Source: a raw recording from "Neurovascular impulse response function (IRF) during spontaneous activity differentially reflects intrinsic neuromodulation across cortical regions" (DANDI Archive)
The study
The authors image the dorsal cortex of awake, head-fixed mice during spontaneous activity, recording population neuronal calcium, a neuromodulator sensor and haemoglobin while tracking pupil, whisking and body movement. They ask whether the coupling between neuronal activity and haemodynamics depends on neuromodulation.

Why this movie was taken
It is one resting-state recording of many, not chosen for what it shows and possibly uneventful. Female Thy1-jRGECO1a mouse with GRAB-NE and EEG electrodes; no stimulus. Windows over both hemispheres, anterior up (the picture may be rotated or mirrored). Left: calcium (jRGECO1a, -6.9 to +13.8% dF/F). Middle: norepinephrine (GRAB-NE, -4.1 to +3.9% dF/F). Right: total haemoglobin (-2.0 to +3.7 uM; dilating vessels brighten). Each pixel is shown as change from its clip median, brighter is more; black surround is outside the exposed cortex. Single cells are not resolved. 181 frames, 0 to 54 s, about 0.3 s apart; in the middle and right panels every second frame is interpolated. Fluorescence was corrected for haemoglobin absorption, but vessel artefacts can remain; motion and bleaching were not corrected. Spatial scale not recorded. Behaviour logged: body movement highest in the first 6 s; pupil 61-64% of eye diameter until about 12 s, then falling to about 40% (recording median 47%).

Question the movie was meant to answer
How do calcium, norepinephrine and blood volume vary over space and time at rest, and how do they relate to each other and to arousal?

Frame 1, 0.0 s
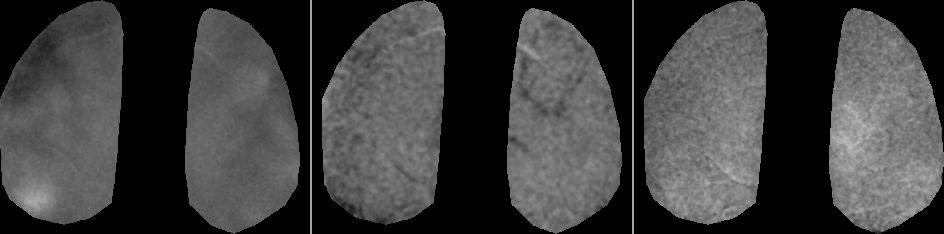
The dorsal cortex of an awake mouse is running on its own activity, with no stimulus. Thy1-driven jRGECO1a sits mainly in excitatory pyramidal neurons, so its signal reports pooled calcium from spiking and from dendrites and axons near the surface. GRAB-NE reports extracellular norepinephrine, which locus coeruleus axons release widely across cortex as arousal rises. Total haemoglobin tracks local blood volume. In other work, active neurons, interneurons and astrocytes relax arteriolar smooth muscle and blood volume rises about 1-2 s later, whereas norepinephrine can constrict vessels through adrenergic receptors. The recording can test whether blood volume follows local calcium, norepinephrine or both as arousal changes.

The behaviour log puts the mouse in an aroused state, moving and with a wide pupil. Even so, calcium is near its clip median over most of both hemispheres. The exception is one posterolateral patch, probably visual or neighbouring cortex, where neurons are more active than in the matching area opposite, while anterolateral cortex on the same side is quieter. The norepinephrine signal is nearly uniform and about 0.8% below its median, so no surge is visible; its fine lines follow vessels and are probably residual artefact. Blood volume is modestly above median, most clearly in medial cortex of the other hemisphere, so it does not mirror the calcium patch at this instant.

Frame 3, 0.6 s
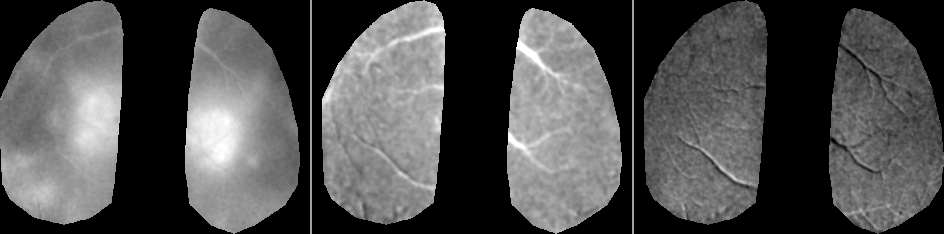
Neurons in both hemispheres switch on together, most strongly in medial cortex, probably as the moving mouse engages its limb and trunk sensorimotor areas. At 0.3 s calcium has risen across medial and posterior cortex, with small lateral foci on both sides. By 0.6 s every region is above its median, and two nearly mirror-image medial domains lead at about 9%, against 4-7% posteriorly and 2-5% anteriorly and laterally. The activation is therefore broad with a medial peak. Callosal connections, shared thalamic drive or movement feedback could synchronise the sides; the frames cannot separate these.

GRAB-NE rises by about 1.7% almost evenly over both windows, as expected if locus coeruleus axons release norepinephrine widely with arousal. The rise alone does not show release: in a control mouse carrying a mutant sensor built not to respond to norepinephrine, the signal swings by a similar amount within seconds. Vessels also stand out here, and their paired light and dark edges suggest the brain shifted.

Blood volume falls by about 0.6 uM, and in every region, so this is a cortex-wide dip and not a local answer to the medial firing. Local dilation is probably still to come; norepinephrine-driven constriction is possible, but 0.6 s is too short to show it.

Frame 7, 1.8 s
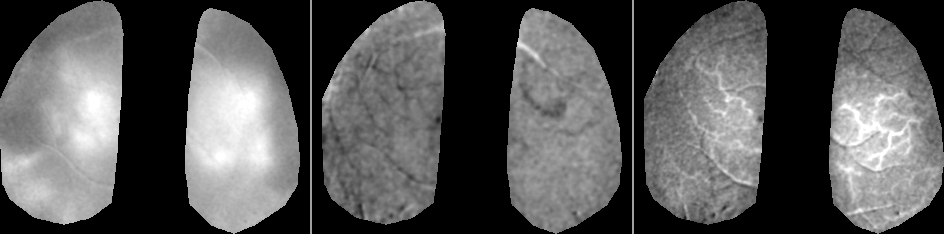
Pial arterioles are now dilating over the cortex that fired, the delayed response the last note expected. Blood volume is up medially on both sides by 1.2 s, well under a second after calcium took off, by slightly more in one hemisphere. By 1.8 s a whole branching tree has filled there, with a weaker counterpart opposite. The smooth lines that stay dark are probably veins, which widen little this early. Branches may be recruited by dilation conducted along the endothelium, or by calcium activity, which had itself spread laterally by 0.9 s.

The neurons do not return to rest between these frames. Medial calcium stays at roughly 7-12% above median, easing at 1.2 s and climbing again at 1.5 s, more strongly in the hemisphere with the weaker dilation. These are ripples on one sustained activation, and posterior, lateral and anterior cortex share it.

GRAB-NE keeps rising to about 1.6% at 1.2 s, then drops to just below median by 1.8 s as volume rises everywhere. Its dark vessel-like lines suggest haemoglobin absorption contributes, so neither rise nor fall is secure evidence of release. Such a broad change cannot alone explain focal dilation, which fits local neuronal drive better.

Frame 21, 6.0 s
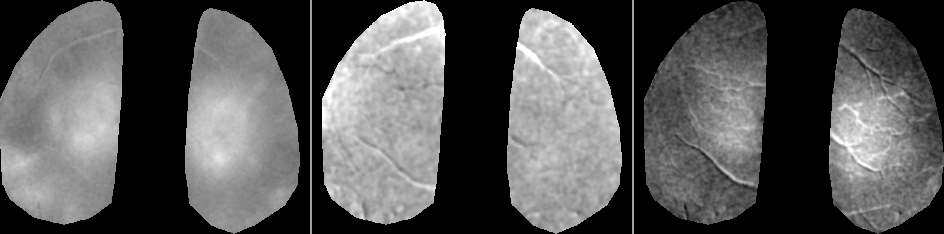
Neurons across both hemispheres stay strongly active for about as long as the mouse moves most. Medial calcium peaks at 2.1-2.4 s at 12-13% or more, since it overfills the display range there, then holds near 9-12% until 5.7 s and falls to about 8% at 6.0 s. Posterior, lateral and anterior cortex are raised throughout too, so this is one sustained, probably movement-linked activation with ripples on it, and it is fading only now.

Blood volume follows. The weaker arteriolar tree fills by 3.0 s, supporting a response there, and medial volume peaks at 3.6-4.2 s as the rise spreads from branches into a diffuse glow, probably penetrating arterioles and capillaries filling downstream. The peaks are about 1.2-1.5 s apart, although sustained drive makes any single lag uncertain.

Two sharp dips, at 2.4 and 6.0 s, lower volume in every region at once, and GRAB-NE rises at both, reaching its highest here (1.6%) at 6.0 s. Its dark branches match the dilated arterioles and fade with them. Cortex-wide opposition of this kind fits residual haemoglobin absorption riding on a systemic pressure or breathing fluctuation; broad norepinephrine release with constriction would look similar, so the frames cannot decide.

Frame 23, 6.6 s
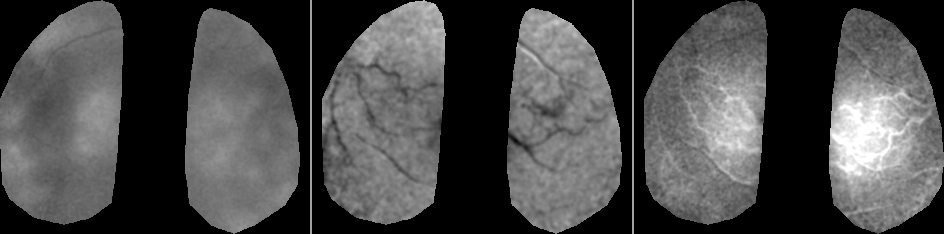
Neurons are shutting down across cortex as the period of greatest movement ends, while medial cortex stays full of blood. Medial calcium falls from about 8% to 3-4% in both hemispheres by 6.6 s, with the clearer remaining patch in the hemisphere that dilates less. Vessels still answering activity that has already passed would explain why medial arterioles and the tissue between them remain brightly filled.

The rebound in volume since 6.0 s is a different matter. It appears in every region, and in the more strongly dilating hemisphere anterior and lateral cortex regains about as much as medial cortex. That is better read as recovery from the cortex-wide dip at 6.0 s than as a fresh medial dilation. A pressure or breathing fluctuation shared by the whole surface could produce it, as could relief from a widespread constrictor.

GRAB-NE drops by about 1.8% in the same 0.6 s, although the logged pupil remains wide. Its darkest branches largely match the filled arterioles, so haemoglobin absorption accounts for part of the drop. The rest could be waning norepinephrine as movement ends, leftover absorption or brain shift.

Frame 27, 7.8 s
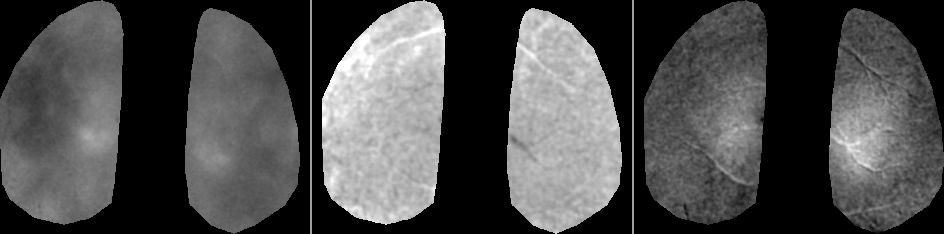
Arterioles narrow again across both hemispheres, and cortical blood volume drains toward a small medial core. The branching tree fades at 7.2 s, and by 7.8 s mainly a proximal-looking medial trunk and a diffuse glow remain in the hemisphere that dilated more. Lateral and anterior cortex falls too. Waning neuronal drive can explain the medial part, because calcium there had dropped from 3-4% at 6.6 s to about 1% at 7.2 s.

GRAB-NE climbs nearly everywhere, to about 1.8% above its median, while the logged pupil is still wide and without a large calcium burst. Its dark arteriolar branches vanish as those vessels narrow, so reduced absorption contributes. The rise over medial tissue does not escape this explanation, because blood volume there is still high but falling steeply over the same interval. Norepinephrine release, with adrenergic constriction adding to the volume loss, therefore remains possible but unproven.

Medial neurons restart weakly, at about 2-3%, in small, paired foci by 7.5-7.8 s, probably too recently for vessels to have answered.

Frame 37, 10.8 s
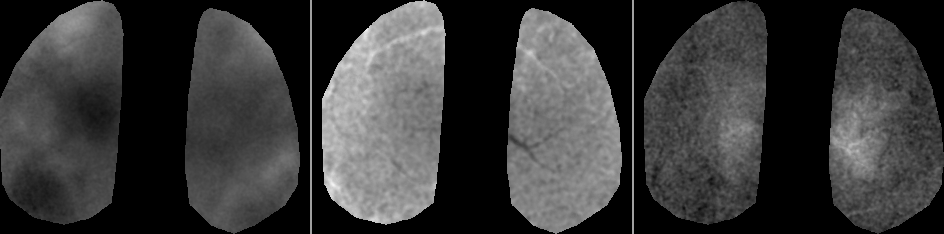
Cortical activity breaks from sustained medial firing into brief, shifting events. The medial foci weaken by 8.7 s as a lateral patch, probably somatosensory cortex, lights up mainly in one hemisphere, and anterior cortex there flares at 9.0 s. At 9.6 s calcium rises briefly in every region of both hemispheres, most in medial and posterior cortex. Small foci follow, and by 10.8 s medial and posterior neurons fall below median on both sides, further in one hemisphere, whose anterior cortex stays relatively active. Local circuits or uneven input, perhaps whisking, could give the patchy events; the 9.6 s rise suggests a shared drive.

Medial blood volume swells modestly at 8.4 s, a plausible answer to the paired foci, then shrinks to a dim core. Lateral volume falls below median despite brief firing there, so short bouts may be too small to dilate vessels.

GRAB-NE dips to 0.4% at 9.0 s, jumps to 2.3% at 9.6 s, then eases to 0.4% at 10.8 s. The dip comes after volume has already begun to fall, so absorption explains it poorly. The jump coincides with the shared calcium rise and a wide pupil, so a brief arousal with norepinephrine release is plausible, but brain shift, seen in vessels flipping light and dark, keeps this tentative.

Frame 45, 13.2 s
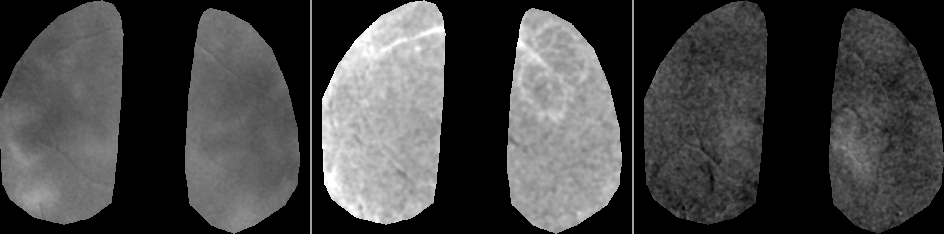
Lateral and anterior cortex fires a strong burst that pairs across the hemispheres, and activity then passes to medial and posterior cortex. Medial and posterior calcium first rises on both sides at 11.1 s. Small lateral foci pair up at 12.0 s and fade. A lateral patch ignites in one hemisphere at 12.6 s, and by 12.9 s a nearly mirrored burst fills anterolateral and anterior cortex, probably face and whisker sensorimotor areas, while medial cortex is quiet. By 13.2 s it has collapsed, and medial and posterior neurons are modestly active on both sides. Shared thalamic drive, callosal coupling or face movement could synchronise it.

Medial blood volume rises modestly at 11.4-12.0 s, within a second of the 11.1 s medial and posterior activity, which is a plausible driver. Volume then drops in every region by 13.2 s. That is too soon to be the response to the lateral burst, whose dilation, if any, should come later.

GRAB-NE swings from 1.8% at 11.4 s to 0.5% at 12.0 s and back to 1.5% at 13.2 s, opposite to blood volume each time. Release and adrenergic constriction would fit, but the logged pupil begins shrinking at about this time, and changing haemoglobin absorption could also move the sensor.

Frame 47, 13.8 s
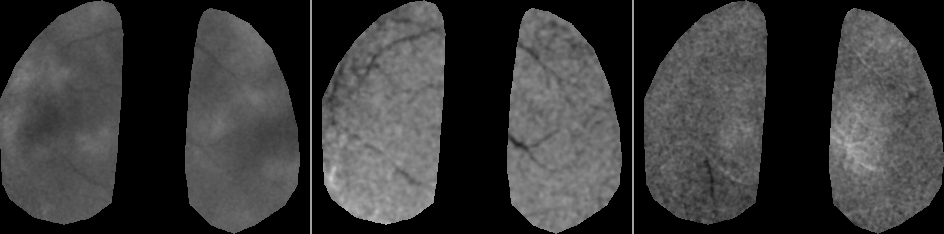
Blood refills both hemispheres almost evenly. Volume rises in every region by roughly 0.4-0.9 uM within 0.6 s, anterolateral cortex gaining nearly as much as medial cortex, although medial cortex on the side that has dilated most before ends with the fullest branching tree. The anterolateral burst 0.9 s earlier and the medial and posterior activity 0.6 s earlier are both candidate drivers. So even a rise also fits a systemic pressure or breathing fluctuation, or release from widespread constriction.

GRAB-NE falls everywhere to slightly below its median, most steeply anterolaterally, as the logged pupil shrinks. Waning norepinephrine release would fit, and would relax adrenergic constriction. But medial sensor lines darken along the filling arterioles, as absorption predicts, and an anterior vessel flips from bright to dark without an equally clear volume change, suggesting residual vessel artefact.

Neurons return to brief local firing: a central-to-anterolateral patch flares in one hemisphere at 13.5 s and breaks into weak foci by 13.8 s. The other keeps fading lateral and medial spots.

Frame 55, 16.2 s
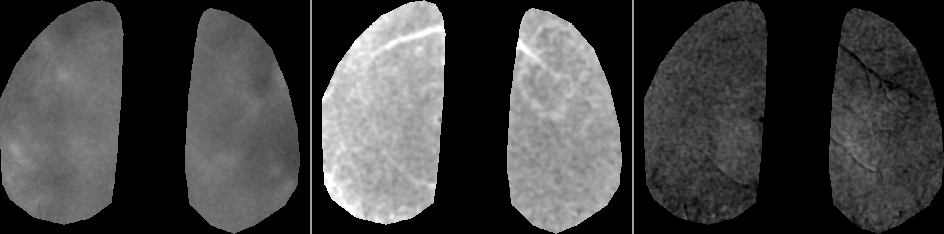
Arterioles constrict across both hemispheres, and blood drains from the cortex after medial volume peaks at about 14.4 s. The drop at 15.0 s is cortex-wide, a small medial recovery follows at 15.6 s, and only a faint medial core is left by 16.2 s. An anterior branch in the more strongly dilating hemisphere stands out at 15.0 s with paired light and dark edges, then turns dark, so brain shift is as likely there as a late vascular answer.

Neurons do not fall silent. Medial and posterior calcium rises to about 3-4% on both sides at 14.7 s, one of the larger medial events since movement ended. Lateral bursts peak at 15.9 s, much more broadly in one hemisphere, and collapse by 16.2 s, when medial and posterior calcium rises again on both sides. The 14.7 s event is followed by falling volume, so coupling fails here; the later ones are too recent to judge.

GRAB-NE climbs from 0.2% at 15.0 s to 1.4% at 16.2 s as volume falls. Noradrenergic constriction would fit, but the logged pupil is shrinking, and an anterior vessel dark in haemoglobin is bright in the sensor, as over-corrected or reduced absorption predicts. This rebound weakens my suggestion that the 13.8 s dip marked a sustained decline in norepinephrine release.

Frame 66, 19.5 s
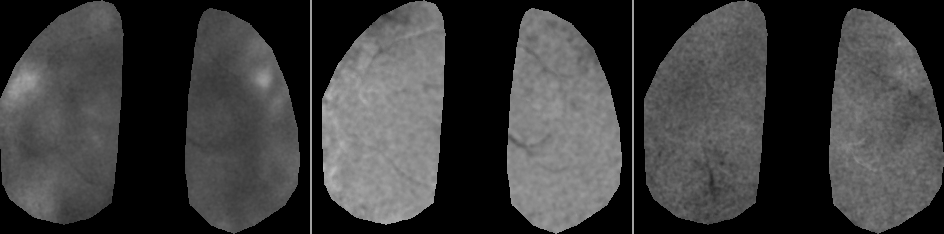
Lateral cortex now fires in shifting bouts followed by silence, and medial and posterior cortex answers once in between. Neurons flare strongly in one hemisphere's anterolateral cortex at 17.4 s, and anterior cortex fires on both sides at 18.0 s. The activity moves posteromedially by 18.3 s, while the opposite lateral cortex joins in. By 18.9 s lateral neurons on both sides fall below median just as medial and posterior neurons rise to 1-3% on both sides, then near-mirrored anterolateral foci return at 19.5 s. This sequence suggests recurrent spread or sequential thalamic input, then network inhibition or withdrawn drive; with the pupil shrinking, it may reflect slower, quieter-state rhythms.

Medial arterioles refill by 16.8-17.4 s and narrow by 18.0 s. At 19.2 s blood volume is slightly raised anterolaterally in the more strongly dilating hemisphere, about 1.2 s after the 18.0 s focus there, a plausible delayed answer. The larger 17.4 s burst gets no clear local counterpart, so coupling looks uneven.

GRAB-NE falls, rebounds at 18.0 s and eases, again opposing volume. The initial drop within 0.6 s seems fast for norepinephrine clearance and sensor unbinding, favouring an absorption contribution.

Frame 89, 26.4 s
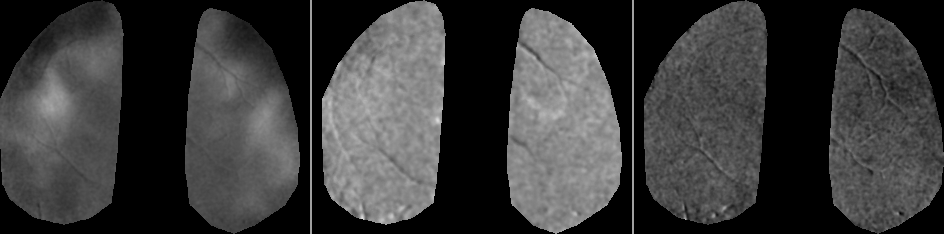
Lateral and anterior cortex swings more widely between population firing and near-silence, broken by one bilateral posterior burst. Anterior cortex fires on both sides at 20.4 s and dies away by 20.7 s. A strong lateral burst lights one hemisphere at 21.6 s; at 21.9 s only its anterior rim still fires, its lateral cortex is deeply suppressed, and lateral cortex opposite is active. Anterolateral cortex pairs again at 22.5 s. At 23.7 s the firing jumps to posterior cortex on both sides, at about 3-5%, and fades by 24.0-24.3 s; by 26.4 s it is lateral again. With the pupil shrinking, this probably reflects slower, quiet-state corticothalamic rhythms.

Blood volume pulses across the whole cortex at 19.8 s, after the medial and posterior activity of 18.9 s, and again at 24.6 s, 0.9 s after the posterior burst. Anterolateral volume in one hemisphere recovers earlier, by 24.0 s, plausibly answering the 22.5 s burst. Volume then drains, lowest at 25.8 s. Paired light and dark vessel edges suggest brain shift, so those lines are not evidence of dilation.

GRAB-NE dips at 24.6 s as volume peaks and otherwise fluctuates without a sustained fall; its anterior vessels flip from bright to dark between 25.2 and 26.4 s, so tonic norepinephrine remains hard to read.

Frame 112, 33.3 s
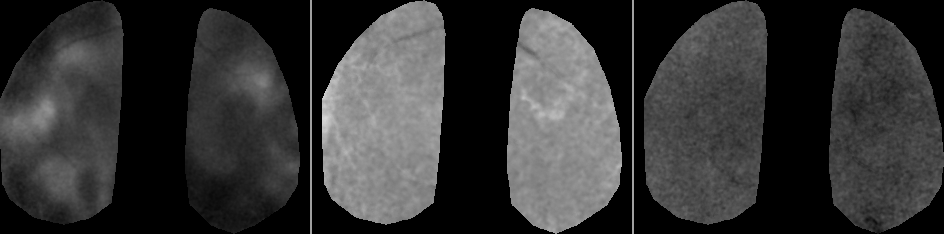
Cortical firing moves between lateral bursts, a bilateral posterior burst and a deep posterior silence. Lateral cortex fires in one hemisphere at 27.0-27.3 s and strongly in the other at 27.3-27.6 s. By 28.2-28.5 s posterior and medial cortex is active on both sides, and by 28.8 s calcium is almost even. Shifting patches follow: lateral at 30.0 s, weak medial and posterior activity at 30.3-30.9 s, and a central-to-anterior bout at 32.1-32.4 s in one hemisphere. Posterior neurons then fall well below median at 32.7-33.0 s, before separate foci appear by 33.3 s. Shared thalamic or callosal drive could pair the bilateral events; local circuits probably dominate the rest.

Anterolateral blood volume is raised at 27.6-28.2 s in the hemisphere that fired laterally at 27.0-27.3 s, a plausible local answer. Volume also pulses cortex-wide at 28.8 s, about 0.6 s after posterior firing, and more strongly at 31.2 s, after the weak medial and posterior activity. It falls to one of its lowest levels at 32.4 s.

GRAB-NE moves oppositely: low at 28.8 and 31.2 s, up 1.2% at 30.6 s. The 28.8 s dip is deepest anterolaterally beside the recent burst, and an anterior vessel flips with volume. Cortex-wide opposition suggests haemoglobin absorption more than a change in locus coeruleus release.

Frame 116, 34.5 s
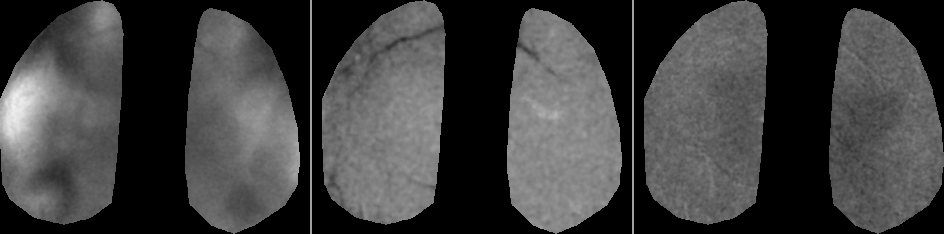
Lateral and posterior cortex fire in alternation, and the swing ends in a strong one-sided burst. The lateral focus fades by 33.6 s and its neurons are deeply quiet at 33.9 s, just as posterior foci light up in both hemispheres. By 34.2 s this reverses: lateral neurons fire, strongest at 34.5 s, while posterior cortex falls silent. The opposite lateral cortex joins only weakly. Such fast on-off switching suggests quiet-state corticothalamic rhythms, with firing followed by inhibition or withdrawn drive. Sampling every 0.3 s could miss faster cycles.

Blood volume is already recovering in every region at 33.6 s and is above median anteriorly and laterally by 34.2 s, while medial cortex lags. It began before the lateral burst, so the 32.1-32.4 s central-to-anterior bout, somewhat over a second earlier, is a better candidate driver; a cortex-wide fluctuation is another. A posterior vessel brightens from 33.6 s and is weaker by 34.5 s, perhaps brief dilation or brain shift.

GRAB-NE falls modestly, and its anterior vessels darken as volume rises, again favouring an absorption contribution over norepinephrine loss alone.

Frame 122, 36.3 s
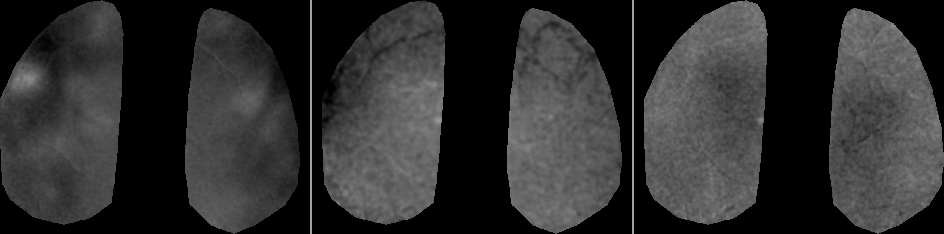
Lateral and anterior cortex alternate again, now with the hemispheres closely paired. The one-sided lateral burst collapses by 34.8 s, leaving a quiet zone beside a strip of activity along the anterolateral rim. Anterior foci pair up by 35.1 s, then lateral neurons on both sides fire strongly at 35.4 s as anterolateral cortex in front of them falls silent. By 36.0 s calcium is nearly even, and a small anterolateral focus follows. Bursts recurring about 0.9 s apart fit a slow corticothalamic rhythm, with callosal or shared thalamic drive pairing the sides.

Blood volume changes little. Lateral and anterior cortex stays modestly raised, easing by 35.4 s and recovering slightly at 36.0 s, which is at most a weak answer to two strong lateral bursts. Medial cortex, with weaker firing, stays blood-poor on both sides, reversing the early medial dominance. Its sharp vessel edges at 36.0 s may be brain shift.

GRAB-NE falls to about 1.3% below median, most deeply anterolaterally near the bursting cortex, and stays higher medially where volume is low. Absorption could shape this pattern; locally reduced norepinephrine remains possible, since the fall is larger than any change in volume here would suggest.

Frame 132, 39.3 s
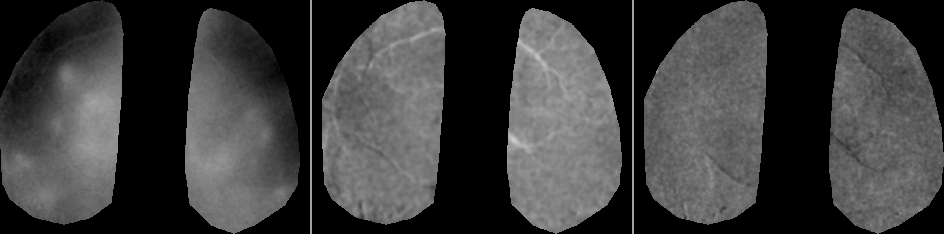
Medial and posterior cortex regain the lead after a run of lateral bursts and silences. The anterolateral focus gives way by 36.9 s to a broad bilateral burst across anterolateral and central cortex, which collapses by 37.2 s, and lateral cortex in one hemisphere is deeply silent at 37.5 s. Posterior neurons rise weakly at 37.8 s, that same lateral cortex fires strongly at 38.1 s, and after near-silence along both anterolateral rims at 38.4 s a small lateral burst follows at 38.7 s. By 39.3 s medial and posterior cortex is active on both sides while anterolateral cortex stays deeply quiet. This probably continues the slow corticothalamic alternation, now engaging a wider shared network.

Blood volume drains by 37.8 s and recovers only modestly from 38.4 s, about 1.5-2 s after the broad burst: at most a weak answer.

GRAB-NE stays about 0.8-1% below median through 39.0 s and only then turns upward. With medial calcium rising too, a brief arousal is possible. But bright sensor vessels match some that are dark in haemoglobin, suggesting absorption error; at 37.2 s one vessel is bright in both, better explained by brain shift.

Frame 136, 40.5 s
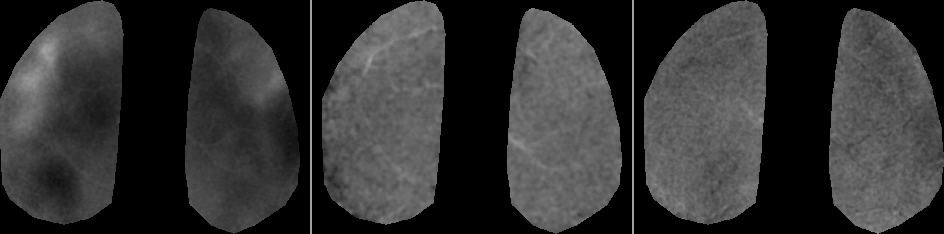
Cortical activity inverts within about 1.2 s: medial and posterior neurons hand over to anterolateral cortex. The medial burst fades by 39.6 s as small posterolateral foci light up on both sides, more strongly in one hemisphere. Anterolateral foci then pair up at 40.2 s. By 40.5 s one has become a strip of firing along the lateral rim, its partner has shrunk to the edge, and medial and posterior cortex is quiet. This fits continued slow alternation, perhaps recurrent spread or sequential thalamic input, with inhibition or withdrawn drive behind it.

Blood volume does answer the medial burst. Medial and posterior volume is raised by about 0.4-0.6 uM on both sides at 40.2 s, about 0.9 s after that burst, while anterolateral cortex, which had been silent, stays near median. That match in place and time favours local drive. Vessel lines with paired edges at 40.2 s, faintly shared by calcium, suggest brain shift, but shift would not fill the tissue between vessels.

GRAB-NE peaks at 39.6 s and is about 0.9% below median by 40.2 s. That fall seems fast for norepinephrine clearance and sensor unbinding, which weakens the brief-arousal reading of the last note. Its brightest vessels are dark in haemoglobin, again suggesting absorption error.

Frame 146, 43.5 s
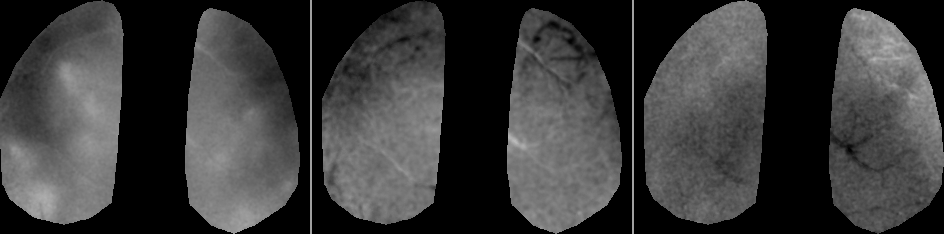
Cortex drops into near-silence and rebounds with one of its strongest bursts so far. Neurons along the anterior rim fire on both sides at 41.1-41.4 s, and in one hemisphere a strip extends posteromedially. By 42.0 s calcium is low nearly everywhere, deepest where that hemisphere had just fired; one lateral focus persists opposite. Lateral foci return on both sides at 42.6 s, one hemisphere fires across anterior and central cortex at 42.9 s, and by 43.5 s activity has shifted medially and posteriorly. This resembles a brief down state followed by rebound, probably reflecting a quieter, small-pupil state.

Blood volume falls at 41.1-41.4 s, then recovers anterolaterally from 42.0 s, plausibly answering the rim activity; the 42.9 s burst came too late to start it. A branching medial vessel stays dark, probably a constricted arteriole.

GRAB-NE rises, then falls anteriorly as volume recovers, and its anterior vessels turn from bright to dark. Absorption fits this regional opposition better than uniform norepinephrine release.

